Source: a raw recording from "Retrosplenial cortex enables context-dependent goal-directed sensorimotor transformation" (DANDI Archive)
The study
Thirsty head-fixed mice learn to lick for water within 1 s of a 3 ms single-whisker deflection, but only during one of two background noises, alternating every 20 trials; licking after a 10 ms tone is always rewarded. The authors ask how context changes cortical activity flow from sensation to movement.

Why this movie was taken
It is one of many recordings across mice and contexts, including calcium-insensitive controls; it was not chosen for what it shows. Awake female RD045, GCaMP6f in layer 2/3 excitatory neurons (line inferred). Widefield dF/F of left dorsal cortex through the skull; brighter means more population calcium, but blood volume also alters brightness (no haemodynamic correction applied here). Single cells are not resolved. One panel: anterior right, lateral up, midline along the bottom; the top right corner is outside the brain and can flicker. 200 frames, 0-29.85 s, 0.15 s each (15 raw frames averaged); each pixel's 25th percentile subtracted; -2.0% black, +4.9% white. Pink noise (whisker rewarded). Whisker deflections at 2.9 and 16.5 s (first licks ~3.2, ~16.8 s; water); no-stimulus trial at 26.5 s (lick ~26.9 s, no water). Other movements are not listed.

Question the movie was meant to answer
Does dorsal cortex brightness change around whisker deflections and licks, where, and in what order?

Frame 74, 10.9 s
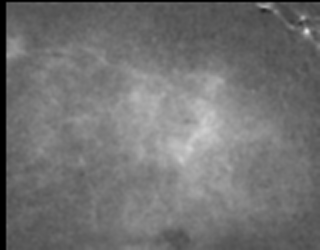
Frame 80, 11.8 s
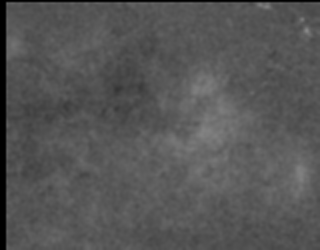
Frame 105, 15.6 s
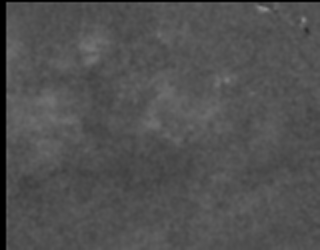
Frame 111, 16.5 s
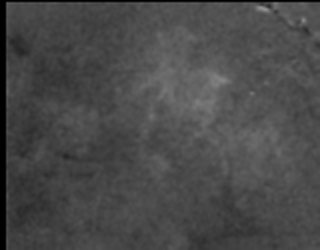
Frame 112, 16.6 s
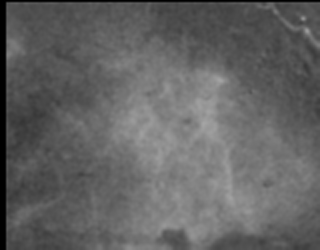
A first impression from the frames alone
The arteries that darken after licks reappear as bright lines at other times, so part of the spontaneous 'oblique band' may be low arterial blood volume rather than calcium. Seen: the narrow bright oblique band at 10.9 s, the short bar at 22.9 and 26.4 s, and the branching line at 28.9 and 29.9 s lie by eye on about the course of the trunk that is black at 4.8-5.7 and 18.3-19.5 s. At 28.9 s a second thin curve also brightens where another dark branch ran. Known: less haemoglobin raises detected fluorescence. Inference: arterial tone swings both ways, and constriction or undershoot adds vessel-shaped brightness that the earlier notes read partly as neural bursts. Tissue shift could also produce lines, but it would more often give paired bright and dark edges.

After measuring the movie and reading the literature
Surface arteries flip from dark to bright
In recordings from three mice, the branching surface vessels that darken after licking or other activity later show as faint bright lines, most likely because they have simply returned to holding less blood, so a narrow bright line in such movies need not be nerve-cell activity.

Active cortex calls in blood, and haemoglobin absorbs both the blue light that excites GCaMP and the green light it emits. In this uncorrected movie surface arteries therefore turn black about two seconds after licking starts. The question was whether the same arteries later turn bright, and whether part of a spontaneous oblique band is artery rather than calcium. No reflectance or GFP recording was available, so blood is an inferred cause.

The bright lines are real and lie on the dark tree. Projected onto every frame and compared with displaced copies, the tree is inverted at 10.4-11.5, 22-23.5, 28.6-29.4 and 29.4-29.9 s (z 5.3-8.7), weakly at 26.4 s, and not at 11.8 s. A template from another recording of the same mouse gives the same result, and the best match is within one pixel of zero shift. Frame averaging could not draw such a tree. The short bar at 22.9 s is asymmetric and may be partly a tissue gradient.

It repeats in 3 of 5 other movies: clearly in RD039, more weakly in RD045 and RD043. Across four recordings from three mice, 11 of 13 dark episodes were followed by a bright phase; the other two were interrupted by the next darkening. One movie was not testable, and the tdTomato control shows bright midline vessels but no arterial cycle.

Calcium gain is not the main cause: frames with the brightest tissue carry almost no vessel pattern, and vessels darken 1.2-2.1 s after tissue brightens. Some gain may add to the 10.9 s line, since the anterior trunk does brighten with its surroundings at zero lag.

The idea of constriction below rest is not established. Subtracting each pixel's 25th percentile adds constant vessel-shaped brightness. Against the quiet first 2.7 s only 10.4-11.5 s clearly exceeds rest. In nine episodes with a pre-event level, five later rose 0.10-0.20 above it, by a comparison that favours a rise; four did not, including both in RD039. Return to resting tone is the simpler reading.

Nor is the band mainly artery. The line is about 23% of brightness at the anterior trunk at 10.9 s, half of that already present at rest. The broad remainder may be calcium or blurred blood volume.

In the passages read, the source paper uses one wavelength, no haemodynamic correction, and the first 120 ms, where slow vascular effects matter little. Vessel-shaped brightening is known in GFP mice (PMC12119086) and vessel artefacts in uncorrected GCaMP (PMC5003860). This is a new case of a known contaminant; green reflectance would settle its cause.

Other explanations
1) Baseline subtraction or median reference alone: makes a constant vessel offset of +0.08-0.10 and guarantees some positive frames. It cannot make lines come and go (sd about three times null in the main movie; z 8.7 at 10.4-11.5 s v 1.3 at 11.8 s). Sets the apparent sign, so much of 'bright' is relative. Contributory.
2) dF/F gain over vessels (F0 = session 5th percentile). For: trunk Q contrast rises at zero lag (derivative r 0.58; level r 0.71 with flank away from water) and P more weakly (0.30; 0.38); a model gives a positive instantaneous term. Against: frames with the brightest tissue have template coefficients -0.03, +0.04, -0.06 in three movies; non-dark correlation with tissue only 0.11-0.20; burst at 24.3-24.6 s gives 0.009. About 10% as main cause; probably adds to 10.9 s, where trunk Q lies on the burst.
3) Tissue shift: predicts paired edges. Best shift 0-1 px, P mainly symmetric; licking frames match poorly. Q at 22.9 s is asymmetric, which fits a shift or tissue gradient. Formal registration could not be run without raw baseline images. About 4%.
4) Neural activity along a cortical strip: about 1% for thin branching lines, but a good candidate for broad flank brightness.

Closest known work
PMC12119086 (opened): nearest. GFP brightness rises and falls inversely with vessel size; vessel-shaped fluorescence increases are sometimes seen on locomotion onset (text and caption of Fig. 4-fig. supp. 3A, B); widefield GFP also shows strong responses. Same: vessel-shaped brightening from reduced occlusion in behaving mice. Differs: two-photon for the shapes, locomotion, and attributed to vasoconstriction. Left as new: only the same arterial tree seen dark then bright in uncorrected widefield GCaMP in 3 mice during a licking task, and the caution that 'bright' is mostly rest against a lowered reference.
PMC5003860 (opened): uncorrected GCaMP widefield shows strong vessel artefacts, removed by haemoglobin correction. Same modality and cause; no bright-artery phase found in passages read.
PMC11023696 (opened): shadow imaging of vasomotion, dilation dims and constriction brightens. Different task and fluorophores.
PMC12604857 (opened): blood volume undershoot 2-4 s after brief whisker stimulation; measured as HbT. Relevant to the less favoured undershoot reading.
PMC11931294 (not opened, abstract): early haemodynamic decrease in large veins with locomotion; relevant to bright midline vessels only.

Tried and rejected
Vessel-minus-flank traces alone: confounded by the calcium gradient around trunk Q, so replaced by template projection with displaced-template nulls. SVD of high-passed movies: PC1 is the arterial tree in main, RD039 and second RD045, but motion or midline vessels elsewhere. A gamma-kernel model explains 44% of the vessel coefficient (26% instantaneous only), too little to separate undershoot from return to rest. My first draft named RD039 as the best case for undershoot; the pre/post comparison went against that and it is withdrawn. Black clipping (2.2% of main pixels) affects only dark-phase depth. Averaging 15 raw frames and 0.8 px smoothing cannot create branching lines that match a tree from another recording, but display subtraction does shift their sign. A 30 s excerpt cannot give an absolute resting tone. Searches for an identical widefield report found none.

